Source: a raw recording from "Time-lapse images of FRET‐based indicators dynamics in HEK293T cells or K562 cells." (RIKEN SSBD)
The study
The authors use FRET indicators to test binding between cells by clustered protocadherins, adhesion proteins involved in neuronal self-recognition. Separately transfected HEK293T populations, one donor and one acceptor, were mixed and imaged live 24 h later on an Olympus FV1000 confocal (60x).

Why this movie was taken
It is one of a set comparing original with optimized linkers and matched with mismatched pairs. This is a matched pair with optimized linkers: both cells express a γB2 chimera with EC2-EC3 from γA3, lacking the intracellular domain. Top, cyan: donor mTurquoise2 in EC1 (405 nm excitation). Bottom, yellow: acceptor Venus in EC5, excited directly at 515 nm, so not a FRET channel. Both panels show the same 27.6 x 7.2 µm field, one plane, 0.046 µm per displayed pixel. 60 frames, about 1.04 s apart, 0 to 61.5 s. Between frames 10 (9.4 s) and 11 (10.5 s), a 515 nm pulse was aimed at an undrawn 2.8 µm circle, 72% from left and 65% from top of each panel. Lightly smoothed, fixed contrast per channel, no drift or fading correction; temperature unknown.

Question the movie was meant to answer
Does donor signal at the contact change when Venus is bleached locally, and how do both channels behave inside and outside the targeted circle over the minute?

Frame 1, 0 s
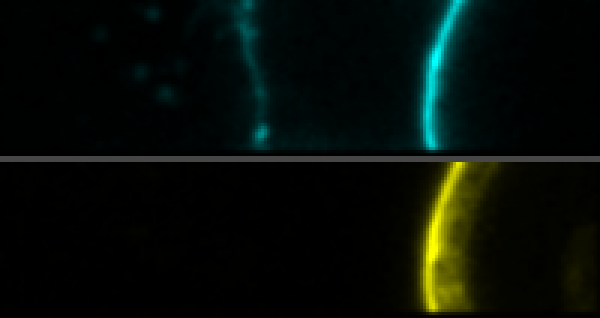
Two HEK293T cells have joined along a shared border, and protocadherin on each is probably binding its match on the other. From other work, clustered protocadherins bind antiparallel across the gap through EC1-EC4: EC2 and EC3 largely set specificity, and EC1 lies against the partner's EC4. That geometry should bring donor mTurquoise2 in EC1 close to Venus in the opposing EC5, so bound pairs could transfer energy and leave the donor partly quenched. Bleaching Venus locally should then brighten the donor there; Venus return would report exchange of protein at the contact.

Before the pulse, both proteins line the same curved border, and the planned target lies on its lower half. The donor is much brighter there than along the thin membrane to its left, probably the donor cell's far side, which has no Venus. This fits trapping by trans binding, although two closely apposed or differently oriented membranes could contribute. Venus also fills a band just inside the acceptor cell, probably protein in the ER and secretory pathway. Scattered donor puncta beyond the far membrane may be vesicles or bits of membrane. Overlap shows that both partners are present, but does not itself demonstrate FRET.

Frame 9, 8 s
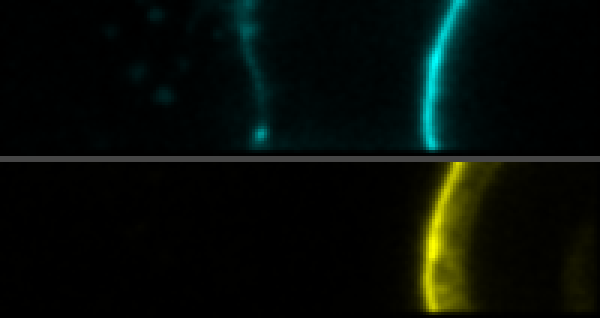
The contact holds steady before the pulse: both proteins keep the same curved border, with no visible shift, gap or spread of donor along it. Little of the trapped protocadherin therefore seems to be lost or redistributed over 8 s, although exchange between bound and free molecules at equilibrium would be invisible here.

Both mTurquoise2 and Venus dim slightly along the border, most likely from repeated imaging rather than loss of adhesion, since its shape and continuity do not change. Any donor rise after the pulse must be judged against this decline.

Inside the acceptor cell, the Venus band keeps changing its fine texture from frame to frame, as expected if it is ER and secretory membrane being remodelled. A brighter Venus patch persists where this band meets the border, within the planned target. The donor has no clear matching patch, so it may be internal membrane pressed against the surface rather than extra bound pairs. The donor puncta only jitter.

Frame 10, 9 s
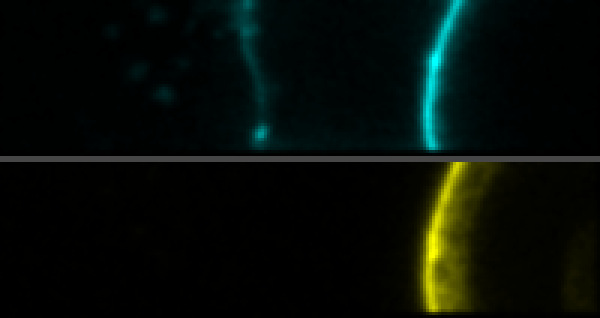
The contact is unchanged in this last frame before the pulse: mTurquoise2 and Venus still follow the same border, and small brightness differences along it are no larger than frame-to-frame flicker. This is the baseline for judging the bleach.

Only the acceptor cell's interior visibly changes. The Venus band beneath the border rearranges within a second, and the dark gap below the bright patch becomes smaller and less distinct, while the border stays put. That contrast supports two pools: mobile internal membrane, probably ER, and surface protocadherin held in a stable contact. The dark region beyond the band is probably the nucleus, which would confine this ER to a thin layer of cytoplasm.

The planned circle spans both pools, so the pulse should bleach internal as well as surface Venus. Only surface Venus can face the donor across the gap, so internal refilling must not be mistaken for exchange at the contact.

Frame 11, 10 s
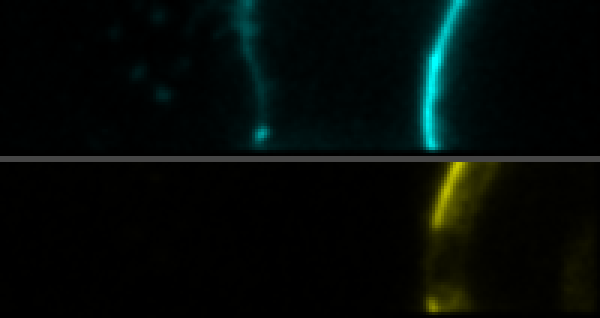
The acceptor bleach appears to release the donor from quenching, the first sign that protocadherins on the two cells are bound closely enough for FRET. Surface Venus on the lower border drops to about a tenth, and the internal band beside it falls too, while mTurquoise2 on the lower border brightens by about 11%, reversing its earlier slight decline. Its upper border and far membrane show no comparable rise. The bleached internal band gains no clear donor-channel signal, arguing against a cyan-emitting Venus photoproduct. The pulse could also photoactivate the donor itself, as reported at 10-15% for CFP and seen for Cerulean (PMC3072413), but two mismatched contacts bleached in the same way rise only 3-5%, so most of the rise here is probably lost FRET. The unbroken donor line shows that the pulse removed fluorescence, not the contact.

Surface Venus ends sharply at the upper edge of the bleach, so unbleached protein has not visibly spread in. Venus also dims outside the target, on the border and inside the cell. Stray bleaching light could explain both; inside, exchange of ER protein through the target during the pulse may contribute.

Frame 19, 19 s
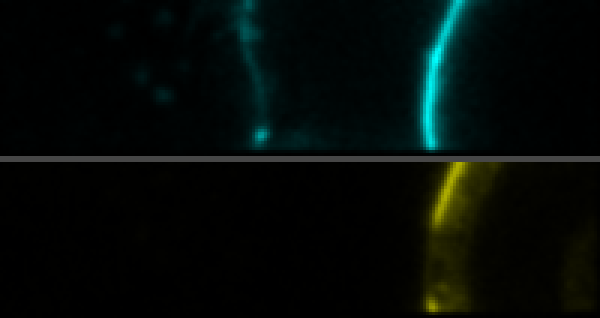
The acceptor cell's internal Venus is remixing while its surface Venus stays in place, which separates the two pools. The bleached band beneath the contact fills within seconds into a dim haze, reaching about 60% of the neighbouring internal band, which itself loses some brightness and contrast. Unbleached protein is therefore probably diffusing in through continuous ER, too quickly for new synthesis.

At the contact, the bleached stretch regains no distinct line of Venus. Its upper edge stays sharp and the bright remnant at its lower end persists, so little surface protein has slid along the membrane in 9 s. The chimera lacks its intracellular domain, so tethering through that domain cannot be the anchor. Lateral assembly is a candidate, since γB4 without this domain packs into ordered arrays between HEK293 cells (PMC11830823). Matched trans binding may help, but mismatched contacts bleached in the same way keep an edge nearly as sharp, so it is probably not required.

The mTurquoise2 rise on the lower border persists with at most slight fading. This rules out one-frame flicker and strengthens the case for lost FRET: the partners probably remain bound, but Venus there can no longer accept energy.

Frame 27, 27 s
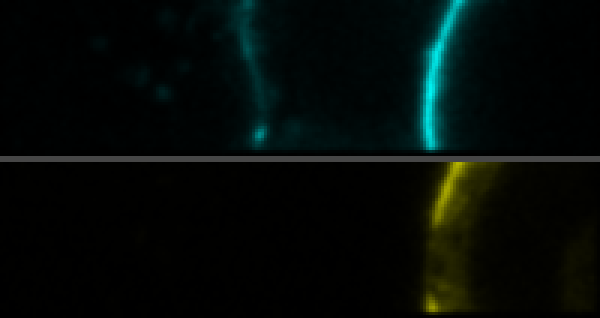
The contact keeps its bleached surface Venus almost locked in place while both cells go on moving internal membrane. Some 17 s after the pulse, no distinct Venus line has re-formed on the bleached border. The boundary with unbleached protein remains abrupt and the lower remnant stays put, so exchange with neighbouring or newly delivered protein must be slow, as expected if surface protocadherins are held in an assembly.

mTurquoise2 on the lower border has faded by about 5% since 19 s, and the border above the target by nearly as much, so its lead over the upper border is unchanged. With no surface Venus returning, donor photobleaching explains this better than restored FRET. The acceptor cell's internal haze still changes texture and refills a little further, from about 60% to about two thirds of the neighbouring band.

In the donor cell, a small punctum appears just inside the far membrane at about 22 s, then fades by 26 s, probably a vesicle crossing the focal plane. Beyond that membrane, one faint punctum drifts away by just under a micrometre.

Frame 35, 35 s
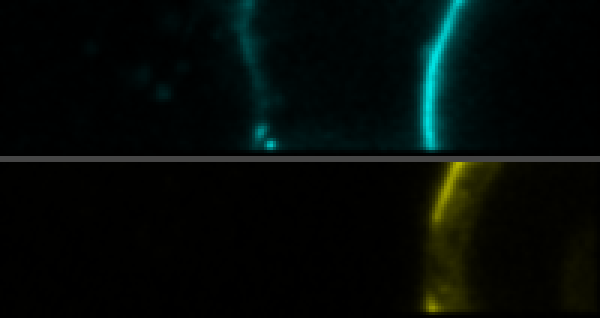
The contact still holds its surface protocadherin in place 25 s after the pulse. No distinct Venus line has re-formed on the bleached border, the edge with unbleached protein has not advanced into it, and the lower remnant stays put while dimming slightly. Both surface pools fade a little, probably from imaging, so a small amount of exchange could be hidden.

The mTurquoise2 rise has begun to erode: its lead over the upper border is now about 6%, down from about 11%. Since surface Venus has not come back, restored FRET is unlikely. Freed donors probably bleach faster, because energy transfer slows donor bleaching, and fading Venus above the target should also release some donors there. Neither says whether donor protein moves along the membrane: a donor that swapped in would meet the same dark Venus and shine just as brightly.

Internal Venus keeps changing texture and creeps up to nearly three quarters of the neighbouring band, so mixing is slowing but not finished. In the donor cell, a second punctum appears beside the bright one at the far membrane at 34 s and sharpens by 35 s, probably a vesicle entering the plane or field.

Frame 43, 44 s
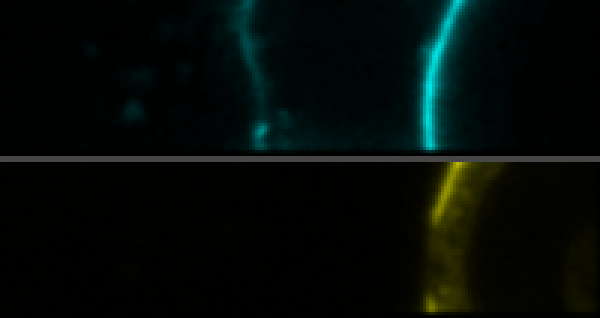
The contact still holds its surface protocadherin 34 s after the pulse. The bleached border has re-formed no distinct Venus line, and the edge with unbleached protein and the lower remnant have not advanced, so exchange there remains slow. mTurquoise2 on the lower border has sunk back to about its pre-pulse brightness, but still leads the upper border by about 5%. Donor bleaching, faster where FRET no longer protects it, explains this better than restored FRET, because Venus has not returned. Internal Venus refills only slightly further.

Donor-bearing membrane away from the contact is more mobile. The second punctum at the far membrane wanders over a few tenths of a micrometre, then is no longer separate by 43 s, as its neighbour briefly elongates. It may have overlapped or fused with that neighbour, or left the plane; this resolution cannot tell.

Beyond that membrane, one punctum barely moves at first, then from about 39 s travels steadily away, covering over a micrometre in 5 s. That persistence suggests transport or flow, perhaps of a vesicle inside an unlabelled neighbouring cell, though drifting membrane debris remains possible.

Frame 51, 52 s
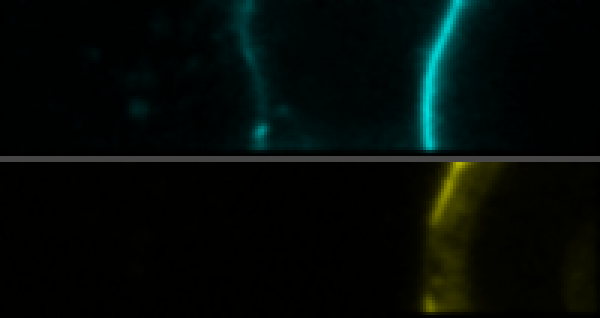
The contact still exchanges almost no surface protocadherin 41 s after the pulse, although its lower part has begun to bow about 0.1 µm toward the donor cell. The edge between bleached and unbleached surface Venus is no blurrier than just after the pulse, and no distinct line has re-formed below it. From other work, a freely diffusing membrane protein (about 0.1 µm²/s) would blur such an edge over a few micrometres in this time, so most surface protocadherin here probably moves tens of times more slowly, perhaps a hundred. mTurquoise2 has lost about 11% on the lower border since the pulse, against about 3% on the uppermost border, so uniform imaging loss does not fit. Freed donors may bleach faster, or a pulse-induced brightening of the donor may be relaxing. Just above the target, a brighter donor patch has faded most, by about a fifth, so membrane there may also be changing.

Small donor-bearing membranes keep moving. At the far membrane, the elongated punctum becomes compact by 47 s and no second punctum separates from it again, so overlap, fusion or departure all remain possible. Just inside, a faint strand appears intermittently, perhaps a tubule grazing the plane. Beyond that membrane, the brightest punctum creeps about 0.2-0.3 µm back toward it, so sustained outward transport now looks less likely.

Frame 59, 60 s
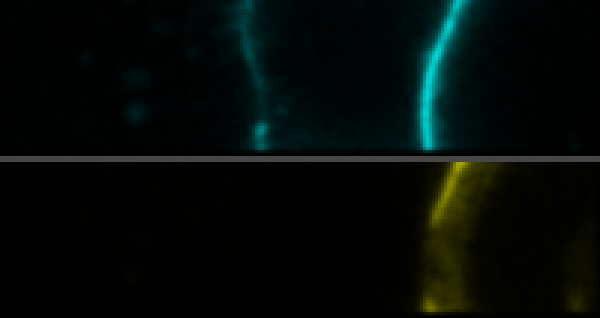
The contact ends the minute with its surface protein still in place: about 50 s after the pulse, the edge of the bleached surface Venus is still abrupt and no distinct line has re-formed below it. mTurquoise2 on the lower border is now just below its pre-pulse brightness, but still about 5% ahead of the upper border, so part of the rise outlasts the fading. A local donor rise that coincides with Venus loss supports FRET between bound protocadherins on the two cells, in a slowly exchanging membrane. This movie alone cannot show that binding depends on matching; two mismatched contacts give smaller rises of 3-5%, yet hold their surface Venus nearly as firmly.

Deeper in the acceptor cell, beyond the probable nucleus, a compact Venus spot appears at about 56 s and persists, probably a vesicle or ER fold entering the plane. A weak but distinct donor-channel spot, about three times the local background, appears at the same moment and place. Venus bleed-through is unlikely, because similarly bright internal Venus lacks it; autofluorescence or internalized donor are both possible.

In the donor cell, the strand inside the far membrane shrinks to a faint dot by 60 s, consistent with a tubule or vesicle leaving the plane.

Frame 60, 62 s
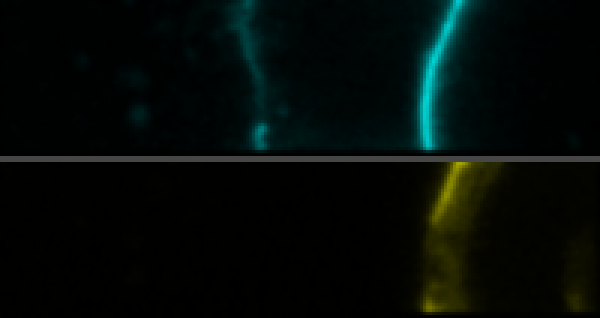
The contact does not visibly change in this last interval: 51 s after the pulse, unbleached surface Venus still ends at the same abrupt edge, no distinct line has re-formed below it, and mTurquoise2 on the lower border shows no new step. Most surface protocadherin therefore remains held in place to the end. A small mobile fraction cannot be excluded, because the acceptor cell's internal Venus haze reaches up to the bleached border and could hide a faint returning surface signal.

That internal haze again changes its fine texture without clear refilling, as expected of ER that keeps remodelling after its protein has largely mixed. The compact Venus spot deeper in the cell persists, with its donor-channel companion. Beyond the donor cell's far membrane, the brightest punctum shifts about 0.2 µm further toward it, which fits confined wandering or passive drift better than directed outward transport.

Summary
Two HEK293T cells adhere along a border where protocadherin on each probably binds its match in trans, bringing donor mTurquoise2 close to acceptor Venus. From 0 to 9.4 s this contact stays steady while both signals fade slightly, Venus more than donor. At 10.5 s, just after the pulse, surface Venus in the target drops to about a tenth and internal Venus beside it falls too, while mTurquoise2 brightens by about 11% along the lower border, as expected if bound donors lose their energy acceptor.

The acceptor cell's two pools then diverge. Internal Venus, probably in ER, refills with a time constant of about 10 s, reaching 60% of the neighbouring band by 19 s and about 80% by the end, by mixing with neighbouring protein. Surface Venus re-forms no distinct line through 61.5 s, and its upper edge stays abrupt, so most surface protein exchanges very slowly. The donor rise does not last in full: the lower border is back to its pre-pulse brightness by about 44 s, although it still leads the upper border by about 5% at the end. From about 30 s the lower contact bows roughly 0.13 µm toward the donor cell in both channels, so the membrane moves although its protein hardly exchanges.

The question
Yes: donor signal rises at the contact when Venus is bleached. Between 9.4 and 10.5 s mTurquoise2 gains about 11% on the lower border but nothing comparable on the upper border or far membrane. The rise holds to about 27 s relative to the upper border, then erodes from 11% to about 5%. Surface Venus in the target stays dark, so returning FRET does not explain the erosion; faster bleaching of freed donors, release of donors above the target as Venus fades there, or relaxation of donor brightened by the pulse could. Outside, Venus dims at the pulse and then fades by about a quarter on the upper border, keeping a sharp edge.

The movie answers this clearly in direction and roughly in amount: the rise corresponds to an apparent FRET efficiency near 10%. Part may be donor photoactivation, which can reach 10-15% in other cyan proteins (PMC3072413). Two mismatched contacts in the same dataset rise by only 3-5%, while another matched chimera contact gains about 12%, one more about 24%, and a matched γB2 pair about 50%. The contrast supports specificity, but single contacts cannot establish it or show a linker benefit.

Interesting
1. Surface protocadherin is nearly locked in place without its intracellular domain. Matched trans binding is an incomplete explanation, because mismatched contacts keep a bleach edge nearly as sharp. Lateral assembly is a candidate: γB4 lacking this domain packs into ordered arrays between HEK293 cells (PMC11830823). Weak binding through the γB2-derived EC1 and EC4 shared by both partners could also contribute. Confidence is high for slow exchange, low for the cause. Compare FRAP at contacts and free membrane, using mutants blocking trans or cis binding, and calcium chelation.

2. The donor rise erodes although Venus stays dark, so the two channels do not simply mirror each other. This says little about donor mobility, because a donor that swapped in would also face bleached Venus. Confidence is moderate for the erosion, low for its cause. Bleach mTurquoise2 directly to test mobility, and pulse donor-only cells to measure photoactivation and fading.

3. A compact Venus spot appears deep in the acceptor cell at about 56 s together with a weak but distinct donor-channel spot. It might carry donor protein taken up from the partner (trans-endocytosis), but confidence is low; autofluorescence is possible. Test with spectral imaging, unlabelled-partner controls, z-stacks and endocytosis inhibitors.

